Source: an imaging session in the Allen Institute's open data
# A slow sawtooth: interneurons in visual cortex track how long a picture has stood still

A neuron shown an unchanging picture is expected to respond and then fade. While this mouse ran, many inhibitory neurons in the upper layers of primary visual cortex did the reverse. A new grating excited them for under a second and then pushed them below their earlier level. While the same grating stayed on the screen they climbed back, for about 25 seconds, until the next change knocked them down again. The full swing was about 60% as large as the effect of running, one of the strongest known influences on these cells.

Deeper interneurons marked the moment of change most strongly and, during running, climbed little on average. Together, the cells also kept reporting exactly which grating was present, even after half a minute. All of this rode on two very different background states, because the mouse sat and fidgeted through most of the first half hour and ran through most of the second.

## The circuit and the experiment

Cortical inhibition comes from several families of cells. Parvalbumin (PV) cells deliver fast inhibition near the cell bodies of pyramidal neurons. Somatostatin (SST) cells inhibit dendrites and other interneurons. VIP cells inhibit SST cells, and are inhibited by them in turn. Layer 1 has its own interneurons, many of which give long-lasting inhibition to the tips of pyramidal dendrites (Abs et al., 2018, Neuron).

Here all of these families could carry the calcium indicator jGCaMP8s, so any family name given to a cell below is a guess. Eight planes, each 400 µm wide, were imaged about 11 times a second in a four-month-old female. They held 455 distinct cell bodies. The 273 "upper" cells lay 32–186 µm down, including 53 in a plane high in layer 1. The 182 "deep" cells lay at 242–312 µm, around the bottom of layer 2/3. Activity is the percentage rise in fluorescence over a slowly sliding baseline (ΔF/F), and differences are given in percentage points. Neuropil means the mesh of labelled fibres around each cell, whose light can contaminate its signal.

The mouse was at an early stage of learning to report visual changes. A static grating stayed on the screen and now and then turned by 90°, among four angles. Licking within a second earned water, and licking too early postponed the change. There were 240 changes in an hour, so a grating lasted from 7 to 67 seconds, typically 10. The mouse was an impatient beginner. It ended 581 of 852 trials by licking early. It answered 106 of the 230 changes that brought no free water (46%), and 7 of 31 sham changes, at which nothing happened (23%).

## 1. A change sets off a brief burst that grows with depth

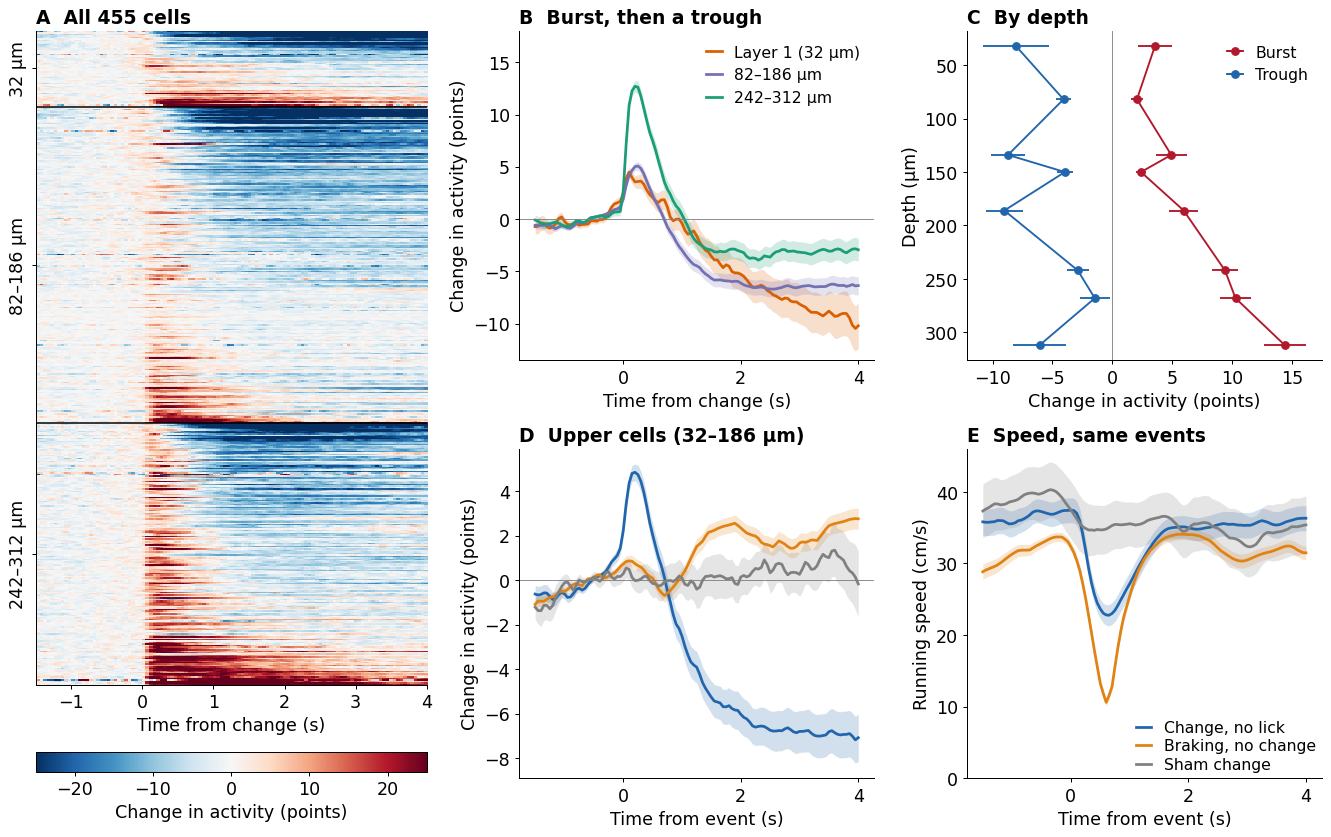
The figure follows the cells through changes that the running mouse did not answer. Only the burst in panel C uses all changes. Bands and bars show standard errors.

Across the session, a change excited 326 cells (72%) within 0.4 seconds. The burst was near its peak by 0.1 seconds and half gone by about 0.55. It involved 88% of deep cells, which rose 10.9 points on average, and 61% of upper cells, which rose 3.8. Its size went from 2 points at 82 µm to 14 at 312 µm (panel C). About nine in ten bursting cells rose for all four gratings. Sham changes moved no cell reliably.

The neuropil burst too, so these fractions may be generous. With all of its light subtracted, 69% of deep and 43% of upper cells still responded. Running did little to the deep burst, which measured 10.6 points in the running mouse and 11.5 in the sitting one.

A fast, broadly tuned response that strengthens toward layer 4, where input from the thalamus arrives, looks like feedforward inhibition. PV cells are its likeliest source, though so many deep cells took part that other families probably joined in.

## 2. During running, half the cells are then suppressed

On 80 changes the mouse was running, received no water and did not lick for four seconds. Two to four seconds after these changes, 238 cells (52%) were below their earlier level and only 43 were above it. Upper cells fell by 6.8 points, a fifth to a quarter of their activity above baseline, and deep cells by 3.2. All four gratings lowered the upper cells, by 4 to 11 points. Layer 1 was divided, with 45% of its cells falling and 21% staying raised, and its average fall ranged from nothing for one grating to 19 points for another.

The obvious rival explanation is that the mouse slowed down, as it briefly did. But its speed was back to 36 cm/s, from 37, while the cells were still down. On 143 occasions it braked even harder with no change on the screen, and the upper cells afterwards rose by 2 points (panels D and E). On the 38 changes after which it ran at least as fast as before, they still fell by 5.1. The trough appeared in 307 cells with no neuropil subtracted and in 205 with all of it subtracted.

The sitting mouse showed no such lasting trough. Two to four seconds after the changes it missed, the upper cells were at their earlier level (+0.2 points), although its fidgeting could have masked a fall.

The cells that running excited most tended to fall furthest (rank correlation 0.43). That combination suggests VIP cells, which are known to be driven by running and suppressed by high-contrast drifting gratings (Millman et al., 2020, eLife). A fresh grating may recruit SST cells, which then inhibit VIP and layer 1 cells. The trough is too widespread to belong to one family, however, so a general loss of excitation may contribute.

## 3. The upper cells climb as the grating ages

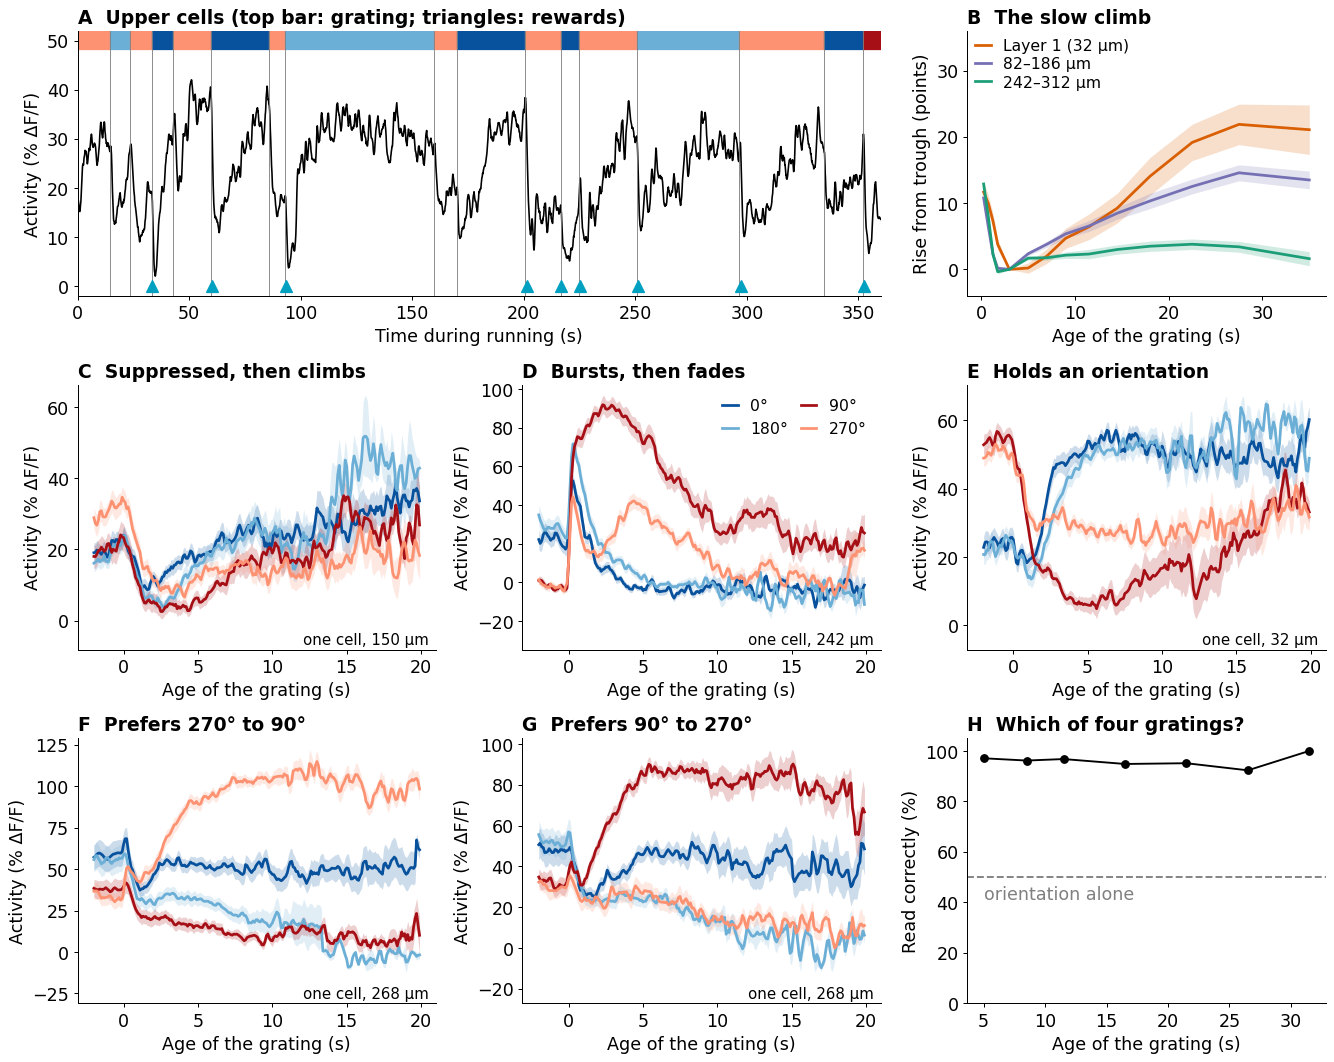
The sawtooth is visible without averaging over trials (panel A, a particularly clear stretch). During running, with speed, licking and reward allowed for, upper cells rose 16 points from the trough by 25–30 seconds (95% interval 13–19). They were halfway there at about 14 seconds. For comparison, going from stillness to running raised them by about 26 points. The layer 1 cells climbed 22 points and the deep cells only 3 (panel B). The top of the curve rests on just 13 long-lived gratings.

Seventeen gratings lasted more than 19 seconds with the mouse running both early and late. Upper cells rose during 16 of them, including all five that had brought no reward. Between about 5 and 17 seconds, 164 cells climbed and 35 faded (panels C and D show clear examples). Of the climbers, 150 were among the cells suppressed by a change. Gratings mostly grew old because the mouse kept licking early, but the climb began without licks or water. On 68 changes with neither, upper cells had regained 2.6 points by six seconds.

Two results complicate the picture. In the sitting mouse the climb was slower, 5.6 points against 10.0 between 5 and 17 seconds. It reached about 11 points by 25–30 seconds, and deep cells climbed as much as upper ones. Also, if every change reset the cells to the same floor, the fall should be greater after an older grating. That held across all changes during running (rank correlation 0.30), but not among the 80 unanswered ones, most of which followed short-lived gratings.

Other work offers two readings. During ten seconds of a drifting grating, VIP and PV cells grow more active while most SST cells adapt (Heintz et al., 2022, Nature Communications). In mice well trained on the flashed version of this task, VIP cells ramp up between familiar images and are suppressed when one appears (Garrett et al., 2020, eLife). The climb could therefore be a release from inhibition that is wearing off, or an expectation of the next change. Release is the simpler guess in a beginner, but this session cannot separate the two.

## 4. The cells keep reporting which grating is there

The climb might suggest that a static picture simply vanishes from the cortex. It did not. The pattern across cells 3.5–6.5 seconds after a change identified which of the four gratings was present on 233 of 240 occasions (97%), judged on trials not used to learn the patterns. The same patterns identified 39 of 41 gratings at 20 seconds and all 19 that lasted beyond 33 seconds (panel H). Running and licking identified only 23%, which is chance.

Orientation alone would allow 50%, because gratings 180° apart have the same orientation and presumably differ only in where their light and dark bars fall. Yet 305 cells (67%) distinguished such twins, and 302 did so with all neuropil subtracted. Two cells in the same plane could hold opposite preferences for 20 seconds (panels F and G). These examples are among the best. In a typical cell, the grating explained only 10–16% of the variation between trials that behaviour and time left unexplained.

Patterns learned in one behavioural state gave the orientation in the other 97–99% of the time, once the overall shift in activity was removed. The exact grating carried over less well, but the loss followed time rather than running. Patterns learned during sitting identified 97% of gratings during running up to about minute 42, and only 64% afterwards. A slow shift of gaze or focus could cause that loss, but eye position was not available.

PV cells are known to be broadly tuned yet individually different, each tied most strongly to pyramidal cells that share its preferences (Znamenskiy et al., 2024, Neuron). The lasting preferences here may be inherited from such partners, with small eye movements perhaps keeping the input alive.

## 5. Running acts much like a switch

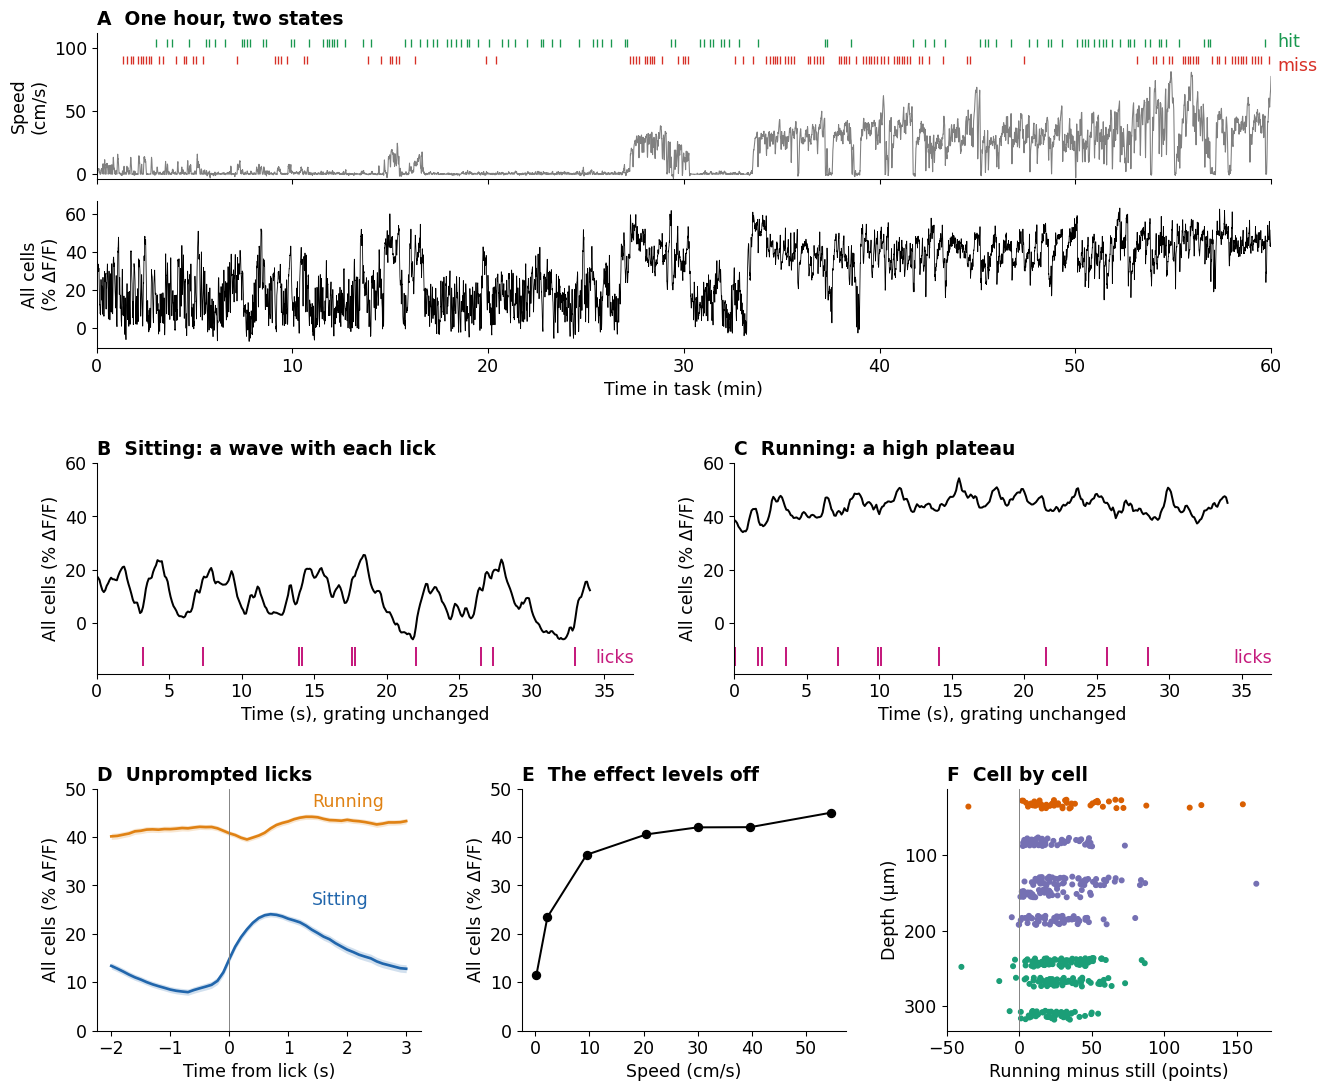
The mouse ran for 16% of the first 33 minutes and 92% of the remainder (panel A). A sliding baseline creeps upward under so long a run and hides much of its effect, so the figure and the levels in this section use each cell's baseline from the first half hour.

Average activity was 11% in stillness and 41% during running. Compared with stillness in the same five minutes, running added 28 points, reliably raising 93% of cells and lowering only three. Slow drift does not explain this. When the mouse stopped for three minutes in mid-session, activity fell from 42% to 14% and then returned to 43%. Nearly nine in ten cells were lower than in both the run before and the run after.

Cells differed greatly in how much they gained (panel F). The median was 24 points, but 12% of cells gained more than 50, and the top tenth supplied a quarter of the total. The rare exceptions could be strong: one layer 1 cell lost 35 points and one deep cell 40. Speed mattered mainly at the low end. Activity was already 23% when the mouse shuffled at 1–5 cm/s and 36% at a slow walk. It then levelled off, at 41% near 20 cm/s and 43% above 35 cm/s (panel E).

The cells also fluctuated together less during running. The average correlation between pairs was about 0.3 in minutes spent sitting and 0.1 in minutes spent running, or 0.19 and 0.07 with all neuropil subtracted. Every one of those sitting minutes was more correlated than every running minute.

Running is known to excite VIP, SST and PV cells alike during visual stimulation (Pakan et al., 2016, eLife). Acetylcholine-releasing axons in visual cortex signal whether a mouse is moving in a nearly all-or-none way (Yogesh and Keller, 2024, eLife). They are a plausible source of this switch.

## 6. In the sitting mouse, unprompted licks come with a wave of interneuron activity

While sitting, the mouse tried the spout about every five seconds, twitching the wheel as it did so. Nearly the whole population rose and fell with these attempts (panel B). Across 211 unprompted licks, 442 cells (97%) rose, and the population gained 13 points. That is about twice the average burst to a visual change, with nothing new on the screen. The wave peaked about 0.7 seconds after the lick and took another two seconds to subside. It persisted in 408 cells with all neuropil subtracted.

The cells began to rise about 0.2 seconds before the tongue touched the spout. This is no evidence of a plan, because the wheel began to move at almost the same moment. Both had reached a fifth of their peak 0.12 seconds before contact. Licks and twitches nearly always came together, so their effects cannot be separated.

During running, 136 unprompted licks produced no net wave (−0.2 points; panels C and D), although 72 cells rose and 98 fell. The cells were already highly active, however, and the mouse braked from 33 to 11 cm/s as it licked, either of which could hide a wave. The sitting wave, about half the size of the running effect, may be a brief step toward the aroused state that running holds continuously. Wheel movement predicted about 40% of the population's fluctuation during sitting. Allowing for it lowered the pairwise correlation from about 0.3 to 0.2, so these waves explain part of the synchrony of the sitting state, but not all.

## 7. The burst is much the same whether or not the mouse answers

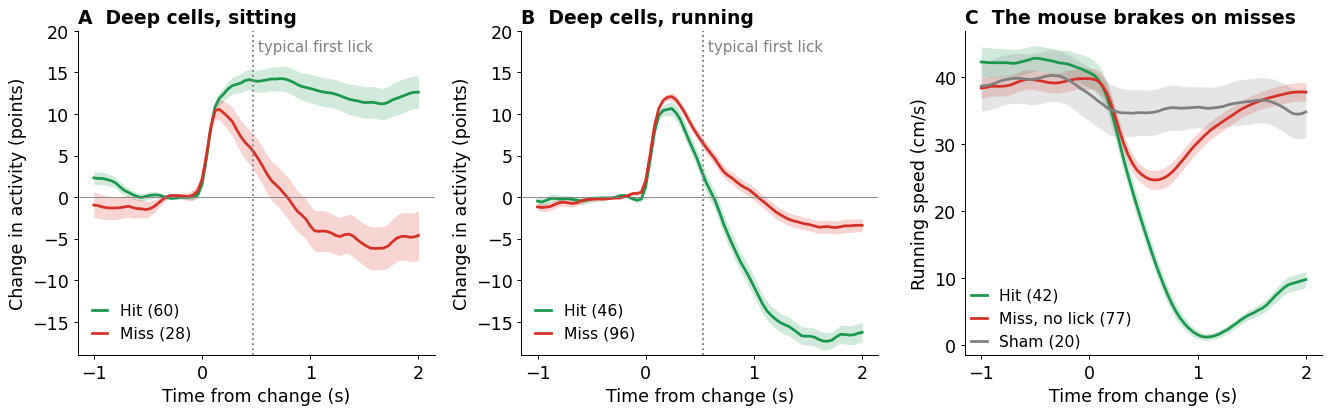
The mouse answered 68% of changes while sitting and 32% while running, typically after half a second. Its chance of licking at comparable moments without a change also halved, from 35% to 17%. Much of the difference was therefore in its readiness to lick.

The deep cells announced answered changes (hits) and unanswered ones (misses) about equally. In the first quarter second they rose 10.1 points on hits and 8.7 on misses during sitting, and 8.8 and 9.8 during running. Neither difference was reliable. The mouse's legs also registered many of the misses. On 77 changes that drew no lick for three seconds, it slowed from 39 to 25 cm/s, against 40 to 35 on sham changes (panel C). Many missed changes therefore still affected behaviour, if perhaps only by reflex.

Hits and misses separated as the mouse acted, and in opposite directions in the two states (panels A and B). About two seconds after a hit, the whole population was up 7 points if the mouse had been sitting. It was down 14 if the mouse had been running and stopped to drink, against 6 after a miss during running. The same water came with both kinds of hit, so movement explains the average late response better than reward does.

Activity just before a change seemed at first to predict the answer. In the sitting mouse it averaged 8% before hits and 15% before misses. That link disappeared once recent movement, licking, reward and time in the session were allowed for (remaining correlation −0.08).

## What this adds up to

In this one session, interneurons carried three messages on different time scales: that the picture had just changed, how long it had stood, and which picture it was. Body movement set the level on which all three were written, and moved the population further than any of them. Yet even during steady running, the upper cells held no constant level, because their activity depended on the last half minute of viewing.

What this does for the cortex remains a guess, since pyramidal cells were not recorded and arousal was seen only through movement. If the climbing layer 1 cells inhibit dendrites, they would gradually shut out feedback while a scene grows stale, and a change that suppresses them would reopen that route for several seconds. If the climbers below them are VIP cells, they would instead lift SST inhibition and make the circuit more sensitive to whatever comes next. Learning the molecular identity of these cells would show how the two effects are balanced.

